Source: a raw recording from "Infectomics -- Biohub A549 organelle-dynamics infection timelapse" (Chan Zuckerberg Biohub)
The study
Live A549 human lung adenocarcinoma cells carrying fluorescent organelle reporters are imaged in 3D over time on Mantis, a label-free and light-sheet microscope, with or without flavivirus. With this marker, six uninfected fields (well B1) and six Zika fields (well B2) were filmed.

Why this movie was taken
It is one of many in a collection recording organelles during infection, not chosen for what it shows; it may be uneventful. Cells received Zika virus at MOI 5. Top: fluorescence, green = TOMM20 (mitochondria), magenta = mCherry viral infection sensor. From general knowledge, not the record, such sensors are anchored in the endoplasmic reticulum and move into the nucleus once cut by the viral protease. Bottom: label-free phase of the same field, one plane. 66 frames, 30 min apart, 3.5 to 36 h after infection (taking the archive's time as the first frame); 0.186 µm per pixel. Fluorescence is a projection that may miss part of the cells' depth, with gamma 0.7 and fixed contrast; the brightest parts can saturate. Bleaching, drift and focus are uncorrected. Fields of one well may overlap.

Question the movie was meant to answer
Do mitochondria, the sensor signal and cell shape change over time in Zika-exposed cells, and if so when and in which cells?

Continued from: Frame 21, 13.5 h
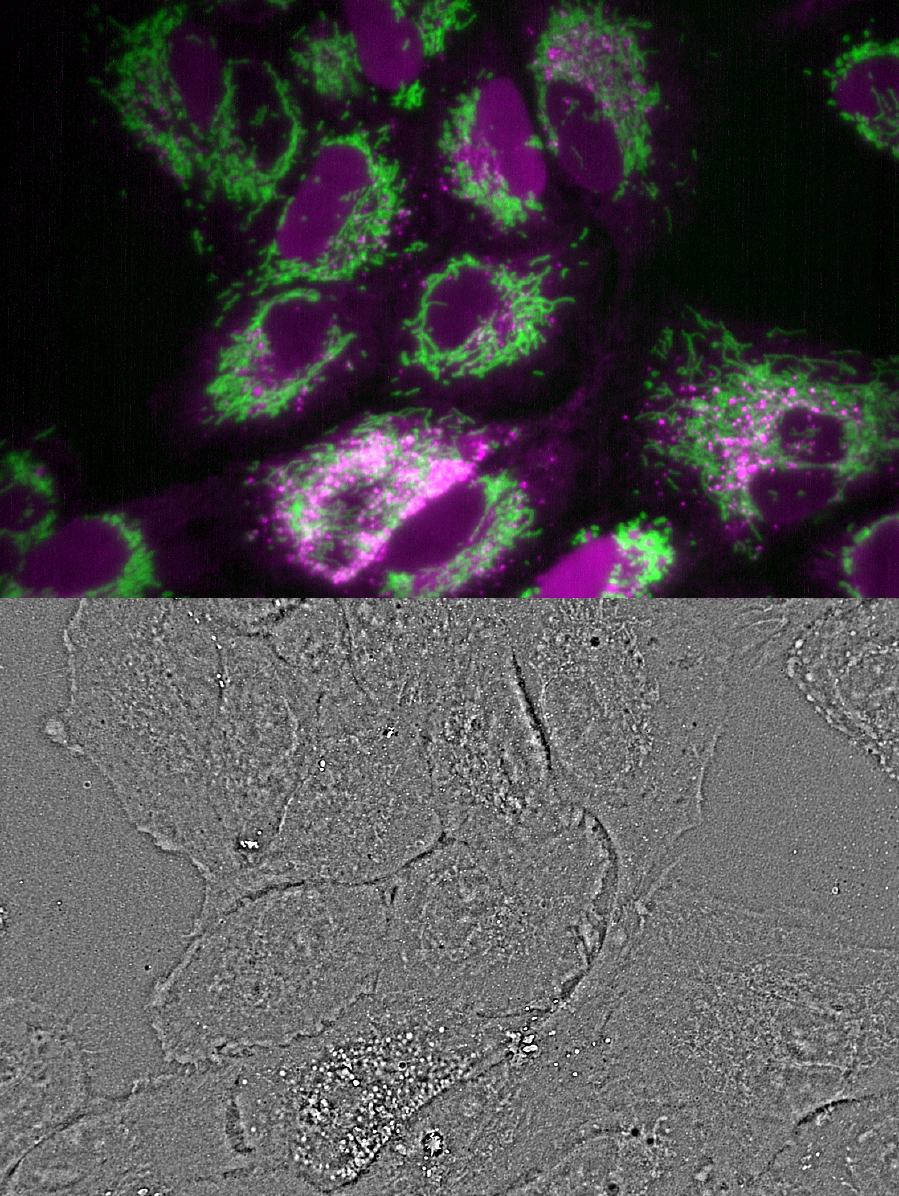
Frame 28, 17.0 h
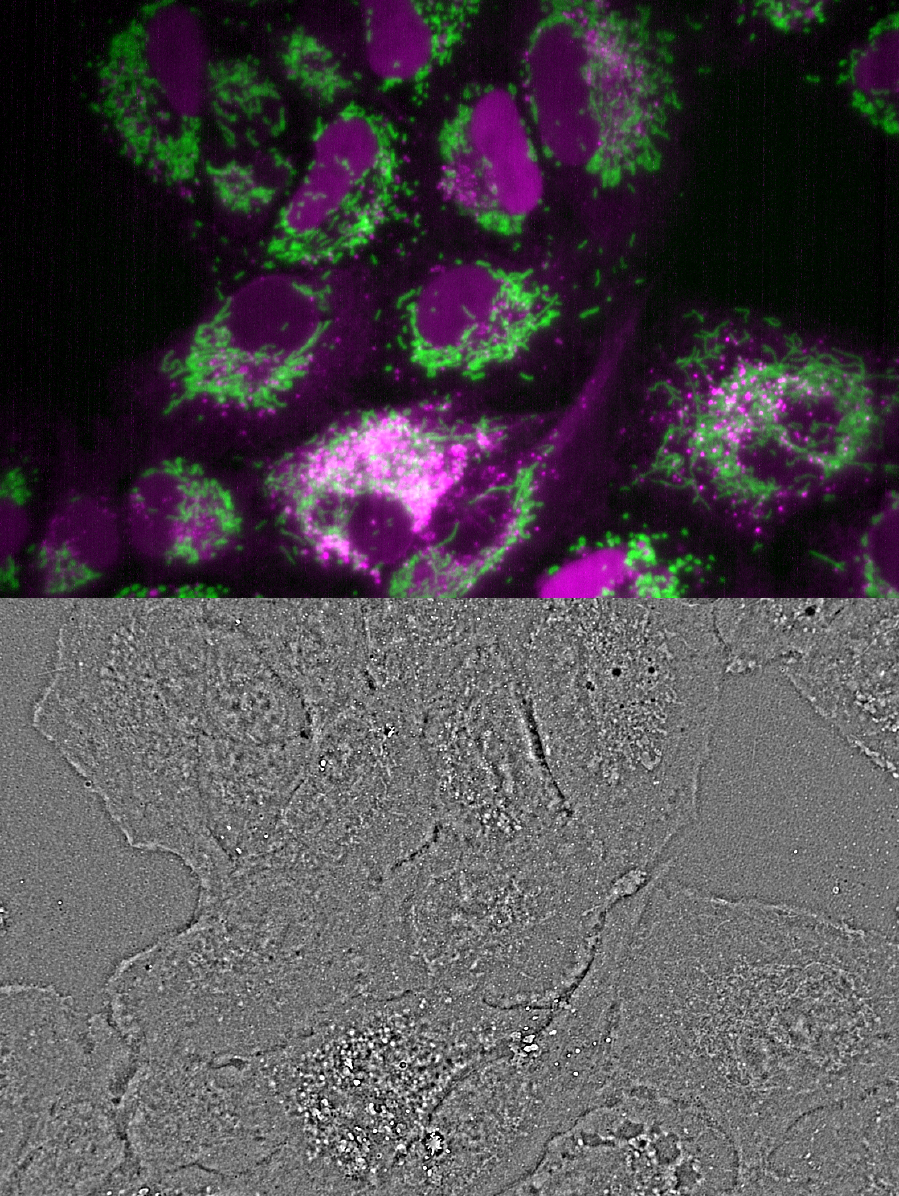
Several cells are now cycling, so Zika exposure has not stopped division across this field. At the upper left, a cell one in from the free edge rounds up at 16.0 h; by 16.5 h it is flattening with its mitochondria in two separate clusters, probably in two daughters. At the lower left, another cell contracts at 16.5 h with its mitochondria in short pieces, as mitotic fission produces, and two small nuclei follow at 17.0 h.

The migrating cell probably enters mitosis too. Its nuclear mCherry climbs steadily from about 14.5 h, then abruptly dims at 17.0 h while mCherry brightens along its long process, as expected if the nuclear envelope opens and soluble mCherry escapes. Nuclear signal can therefore fall without reversal of infection.

The elongated top cell and the lower-edge cell keep bright nuclei, supporting sustained sensor cleavage. The round cell now joins them, its nuclear signal up by roughly half since 13.5 h, while its free-edge neighbour and the binucleate cell stay dim. In the lower-edge cell, among the brightest, mitochondria are already separate short pieces. Clear compartments recur in the granule-packed cell, one now holding dim mCherry, so they are more likely nuclei or lobes than the crowding changes I favoured at 13.5 h.

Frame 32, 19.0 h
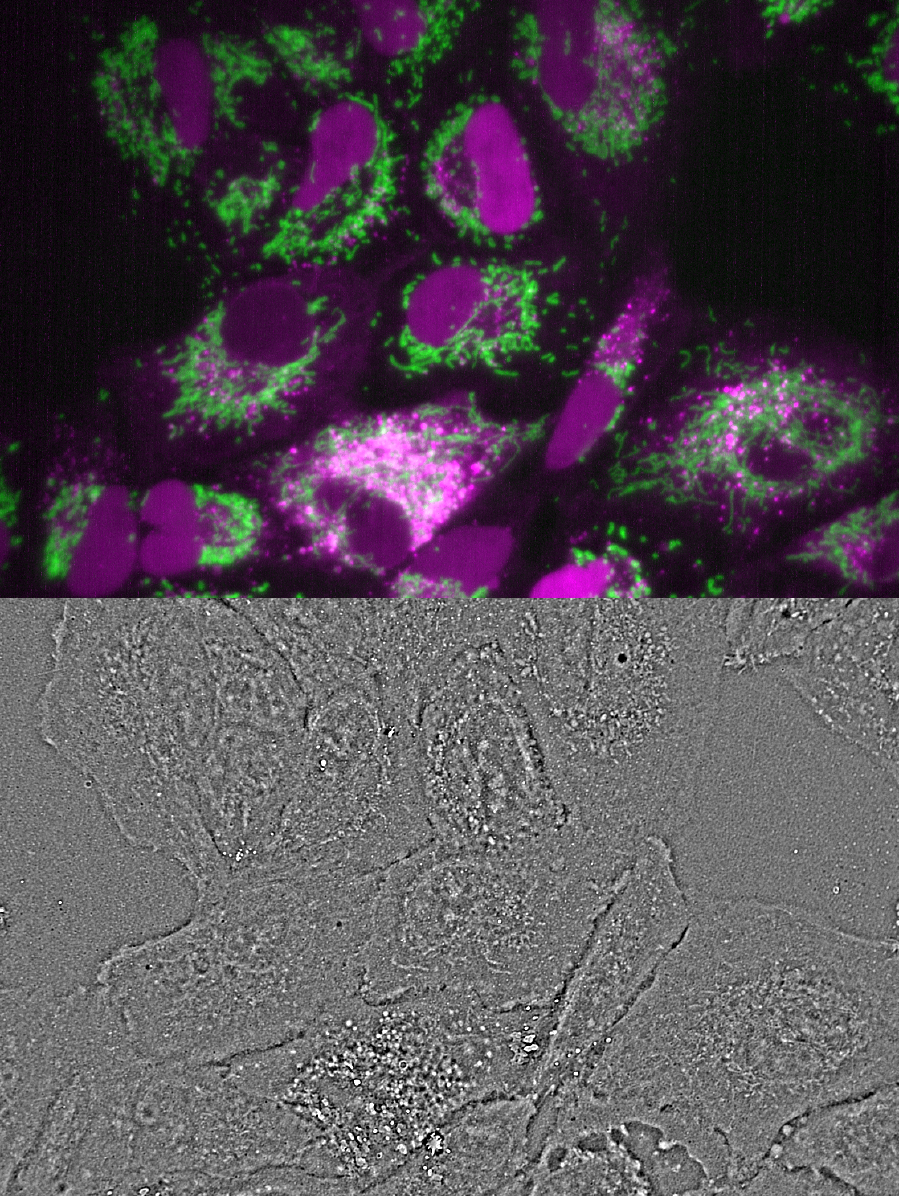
The migrating cell completes mitosis, confirming what its dimming nucleus suggested at 17.0 h. It rounds up at 17.5 h around a dark central region, separates into two bodies by 18.0 h, and by 18.5 h both daughters have compact nuclei full of mCherry. One stays beside the granule-packed cell; its sister stretches along the mother's old process, probably reusing that adhesive track. The lower-left sister nuclei also enlarge and brighten, with mitochondria clustered on their outer sides, and one of them is notched by 19.0 h. Rebuilt envelopes probably re-import existing mCherry, so this recovery is not evidence of new cleavage.

Stronger evidence comes from cells that did not divide: nuclear mCherry rises gradually in the crescent cell and in the round cell just above the granule-packed one, while the round cell's free-edge neighbour and the binucleate cell remain dim. A small field-wide brightening at 18.5 h adds to every cell but does not account for this. It fits staggered protease activity. The elongated top cell keeps its bright nucleus, and by 19.0 h a sharper phase border suggests it is contracting or thickening, from either infection or approaching division.

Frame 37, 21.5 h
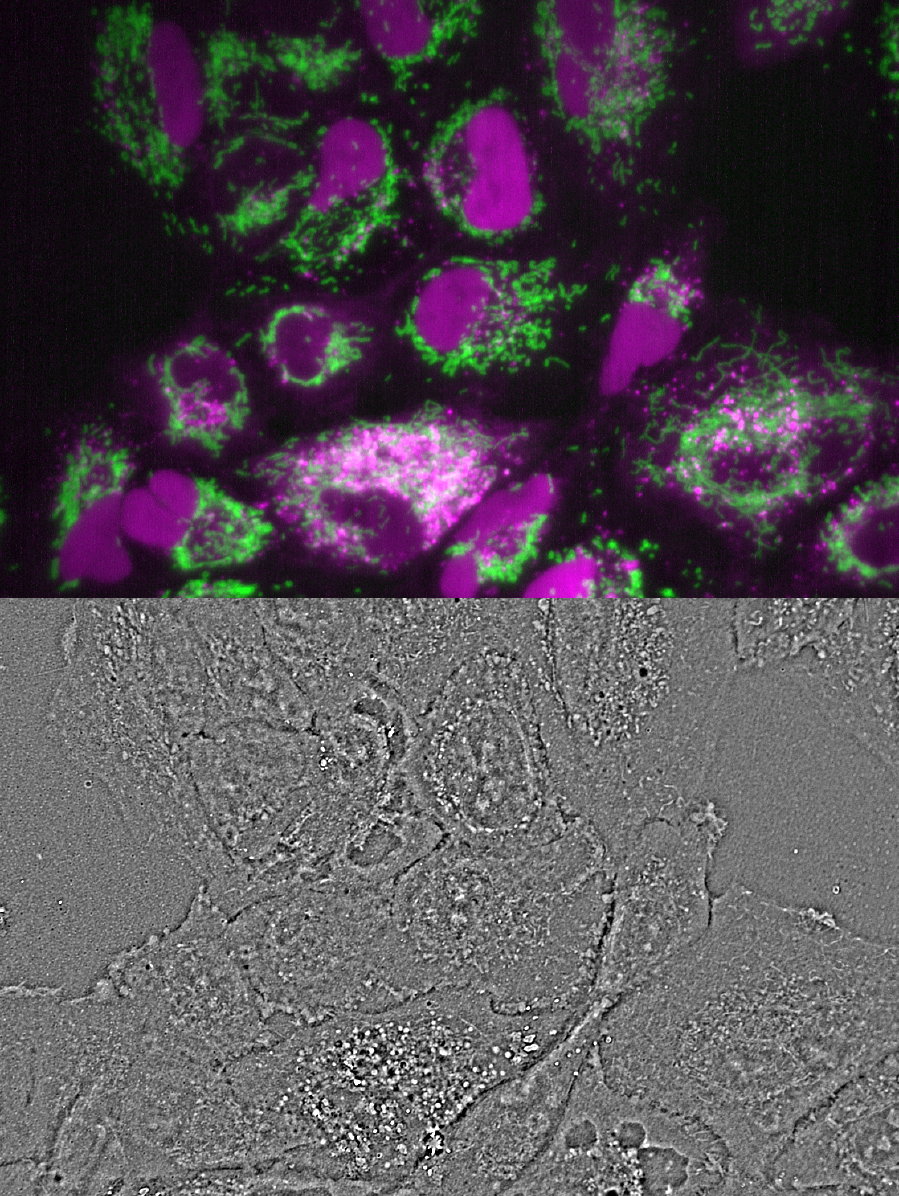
The round cell's dim neighbour at the free edge divides, giving a useful control for the sensor. At 20.5 h it retracts behind a sharp phase border, with mCherry spread through its cytoplasm and mitochondria pushed to the periphery. By 21.0 h there are two bodies, and by 21.5 h both daughters flatten, with TOMM20 tubules around small nuclei. Those nuclei stay dim, whereas the migrating cell's daughters filled with mCherry about as soon after separating. Division and envelope rebuilding therefore do not brighten a nucleus by themselves; this cell probably had little cleaved sensor to re-import. The round cell itself does not divide and its nucleus keeps brightening.

The elongated top cell does not divide either, and its border softens after 20.0 h, so the contraction was not mitotic rounding. Its bright nucleus curves around a juxtanuclear cluster of mitochondria and puncta. In other Zika-infected cells the replication compartment gathers around the centrosome and bends the nucleus into a bean shape (PMC8699624), so a crowded centrosome region and a viral one may be the same place; no marker here separates them.

The migrating cell's outer daughter shortens and broadens toward the bare gap, gathering mitochondria ahead of its nucleus. Mitochondria have shortened somewhat since 11 h in bright and dim cells alike.

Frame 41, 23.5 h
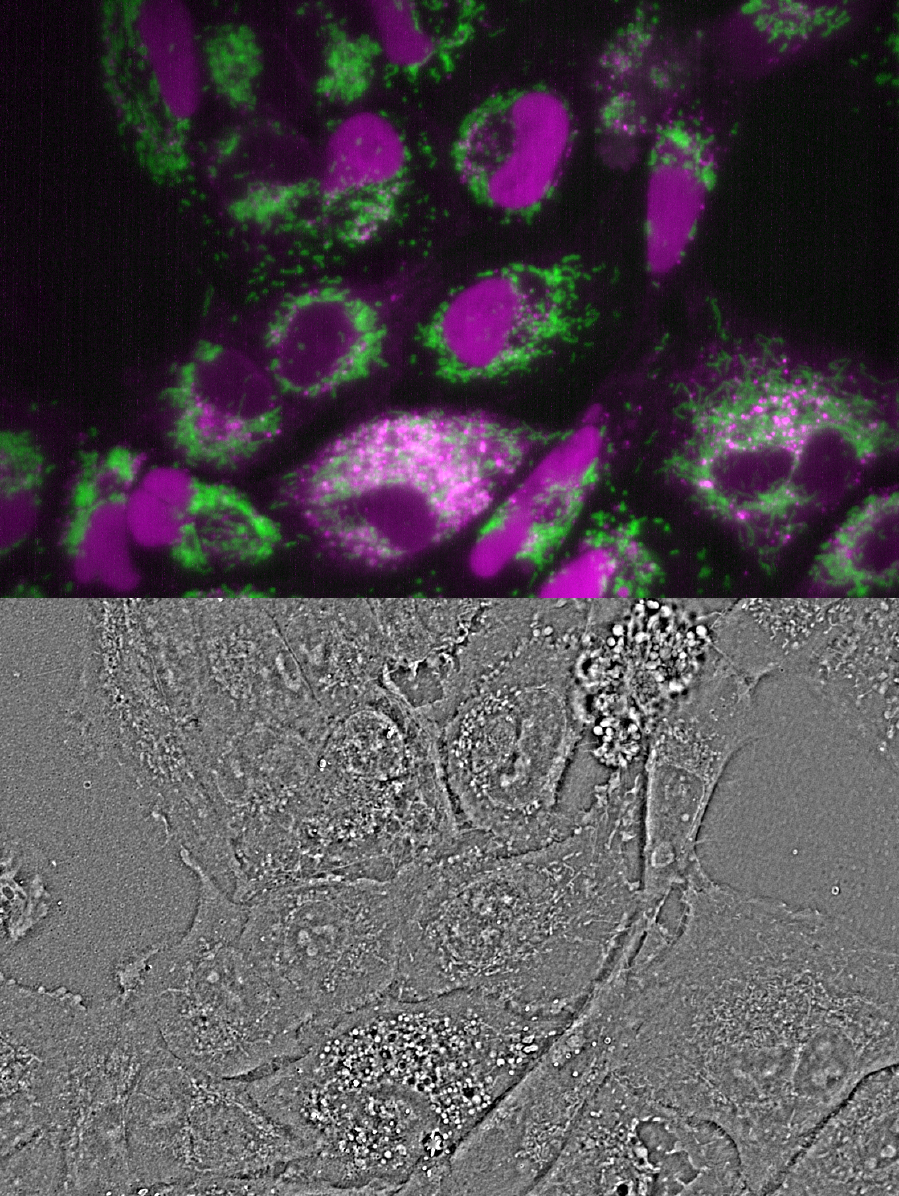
One cell at the upper edge, beside the elongated top cell, dies abruptly. Its nuclear mCherry had risen only modestly, well short of its bright neighbour's. Between 22.0 and 22.5 h its spread body collapses into a mass of refractile blebs; its nucleus disappears and its TOMM20 network is reduced to dim clumps. The mass neither re-spreads nor divides by 23.5 h. This resembles apoptosis, with caspase-driven contraction and blebbing, although this marker set cannot identify the pathway. The lost nuclear signal probably reflects nuclear breakdown or leakage, or the remnant lifting out of the imaged depth. The earlier rise fits infection before death, but one cell cannot prove Zika killed it.

The migrating cell's outer daughter moves more than one nuclear length along the bare gap toward the dying cell, led by mitochondria, while its sister's nucleus becomes a narrow strip along the granule-packed cell. Both stay bright yet viable, so nuclear mCherry does not predict immediate death. The free-edge cell's daughters enlarge their nuclei, which remain dim, strengthening the division control.

In the crescent cell mitochondria are now mostly short pieces, unlike the long tubules of 11 h, while the dim binucleate cell keeps a longer network. Fission from infection or stress is probable.

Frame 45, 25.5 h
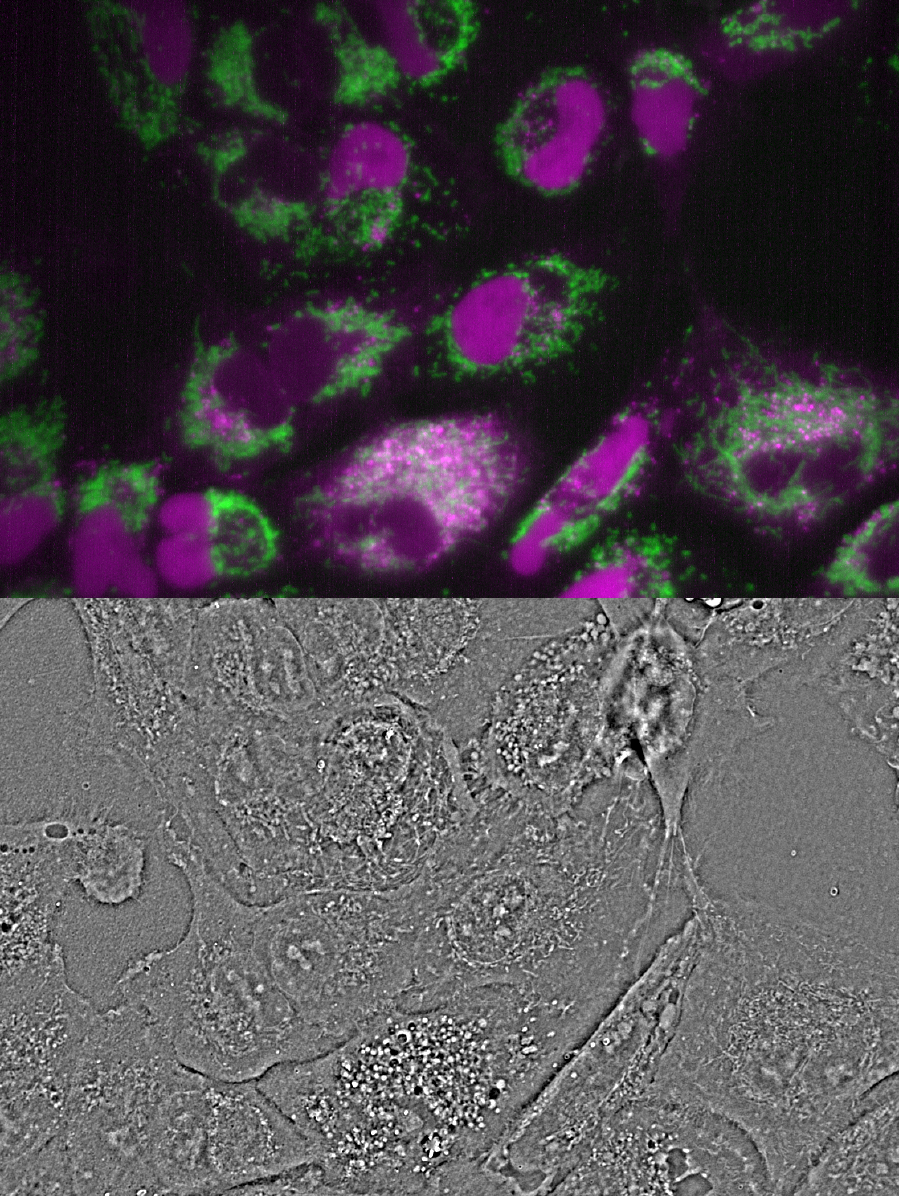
The mCherry-bright cells now share a more distinct architecture: their mitochondria frame a pocket beside the nucleus, which is often indented or lobed. It is clearest in one lower-left cell, where a tight TOMM20 ring forms by 25.0 h against a nucleus that has been notched since about 19 h and is now cleft in two. The elongated top cell keeps its curved nucleus, and beside the round cell's bright nucleus a smooth-edged clearing, free of mitochondria and puncta, grows from about 10 to over 20 µm² between 23.5 and 25.5 h. In Zika-infected A549 cells replication vesicles gather at the microtubule-organising centre on one side of the nucleus (PMC13288479), and in another cell type the compartment bends the nucleus into a bean shape (PMC8699624). These pockets therefore probably reflect infection, although a vacuole remains possible for the clear one without an ER marker.

The migrating cell's outer daughter pulls its nucleus another length or so along the bare gap, mitochondria leading and a thin tail behind. It reaches the dead remnant's site as that mass largely clears. Its sister's nucleus narrows at the waist, probably squeezed in the confined body.

The free-edge cell's daughter nuclei come together and the mitochondria leave the space between them. No clear membrane separates them, so overlap or failed cytokinesis is possible. Both stay dim.

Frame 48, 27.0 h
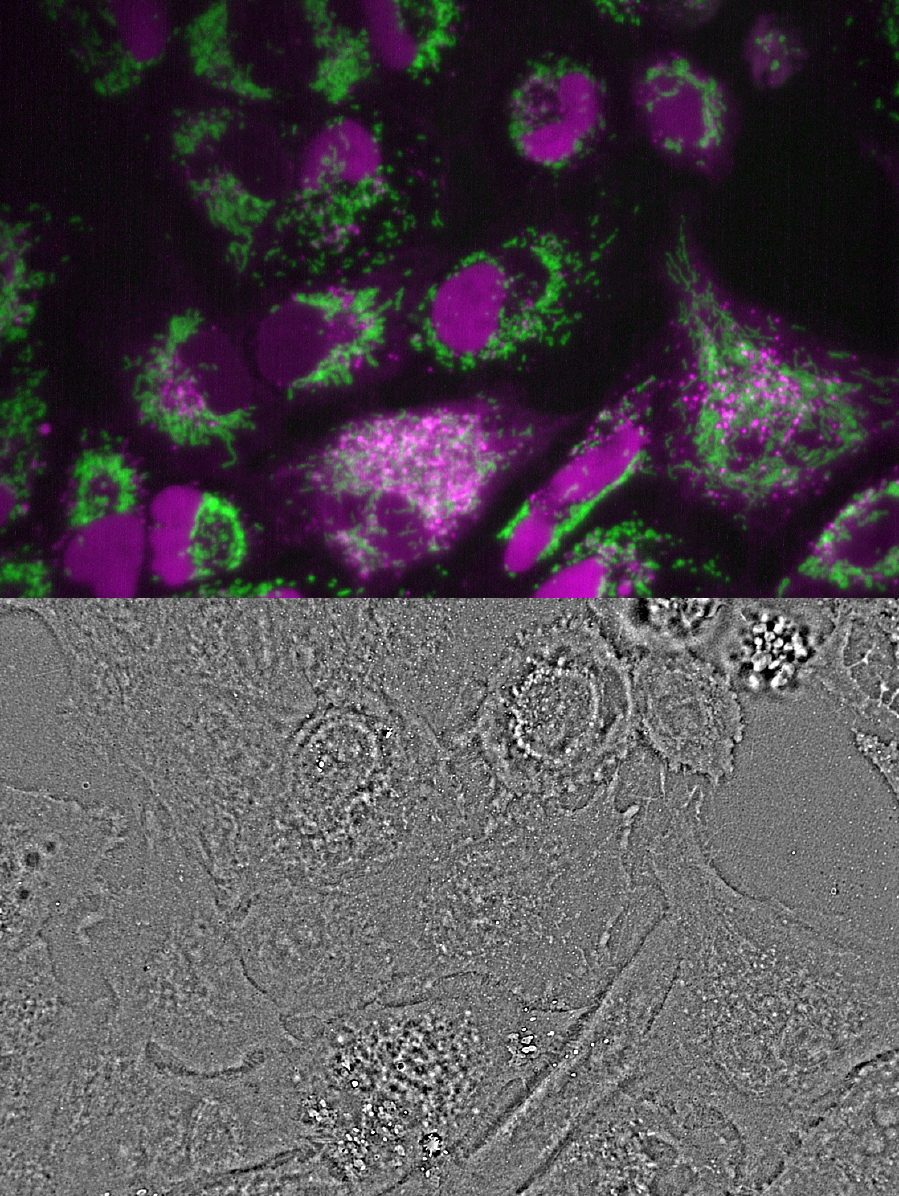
A second cell death follows the first. The cell at the top of the field, across the bare gap from the migrating cell's outer daughter, still has a spread TOMM20 network at 25.5 h. It rounds by 26.0 h and is a cluster of refractile blebs with little TOMM20 left by 26.5 h, an apoptosis-like sequence. It was only partly in view, with diffuse mCherry but no bright nucleus evident beforehand, so infection cannot be assigned.

The outer daughter withdraws its tail by 26.0 h, then spreads a ruffled margin while mitochondria surround its nucleus. The nucleus looks dimmer, perhaps through flattening or leakage. Into the vacated ground, the binucleate cell extends a taper filled with long parallel TOMM20 tubules; its nuclei remain dim.

The elongated top cell rounds, its nucleus curving further around the pocket. The round cell's clear pocket nearly doubles to about 40 µm² by 26.5 h, arched over by mitochondria, and a second lower-left cell develops a mitochondrial ring, strengthening the link with bright mCherry. The free-edge cell's daughter nuclei separate across a visible border, so failed cytokinesis now looks unlikely.

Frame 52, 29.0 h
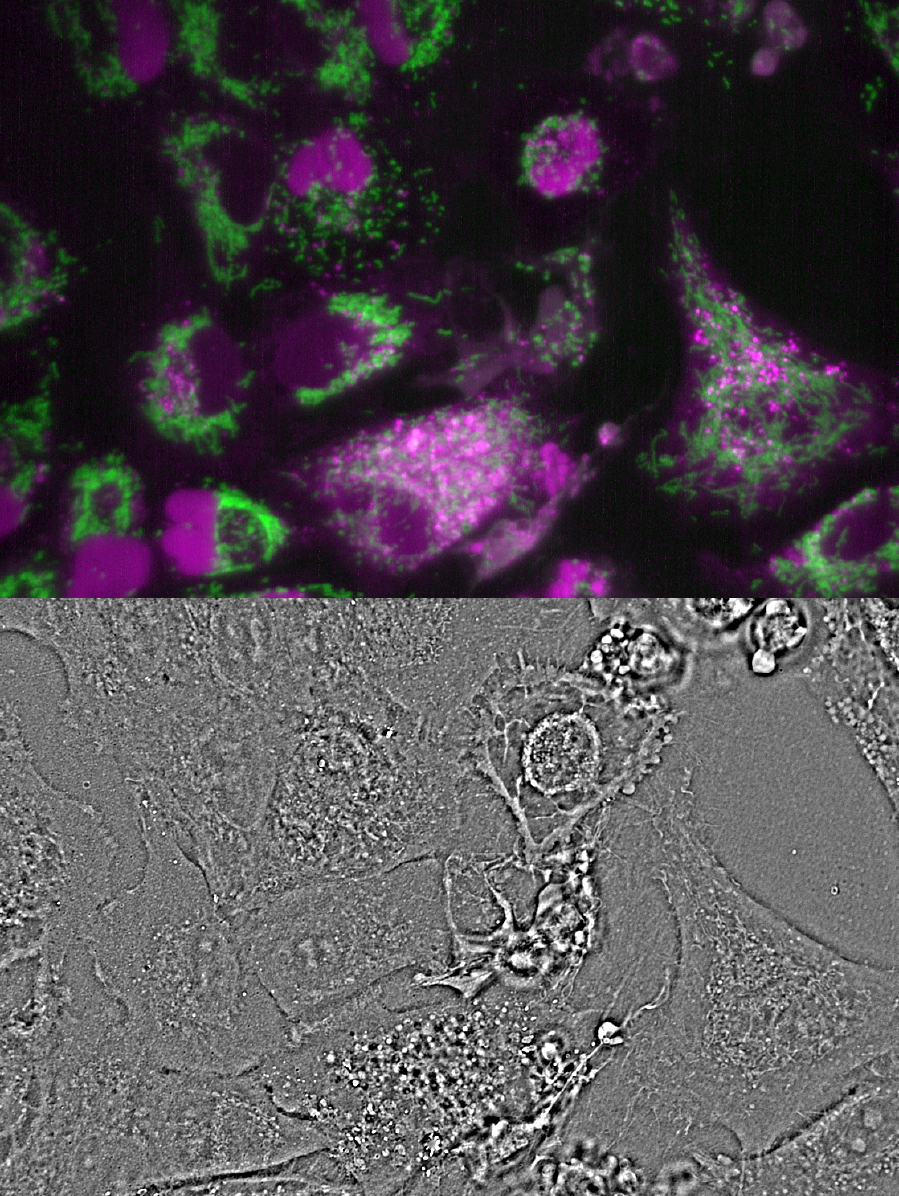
Death now spreads through the cells with bright nuclear mCherry. By 27.5 h, the round cell just above the granule-packed one and the migrating cell's inner daughter collapse. In the first, which held the large clear pocket, mCherry spills from a shrunken nucleus into the cell body, suggesting loss of nuclear containment; both then bleb, with TOMM20 reduced to clumps. The outer daughter follows by 28.5 h and the lower-edge cell by 29.0 h. The shared contraction and blebbing resemble apoptosis.

The elongated top cell shrinks around its nucleus, leaving retraction fibres; retained nuclear mCherry argues against mitosis, so it may be dying too.

The dim binucleate cell and the dim free-edge cell's daughters stay spread with organised mitochondria, which strengthens the link I would not draw from one death: sustained sensor cleavage probably marks cells at risk. It does not set the timing, because the bright lower-left cells survive with their mitochondrial rings. Bright mCherry fragments lie against the granule-packed cell, but uptake cannot be distinguished from overlap.

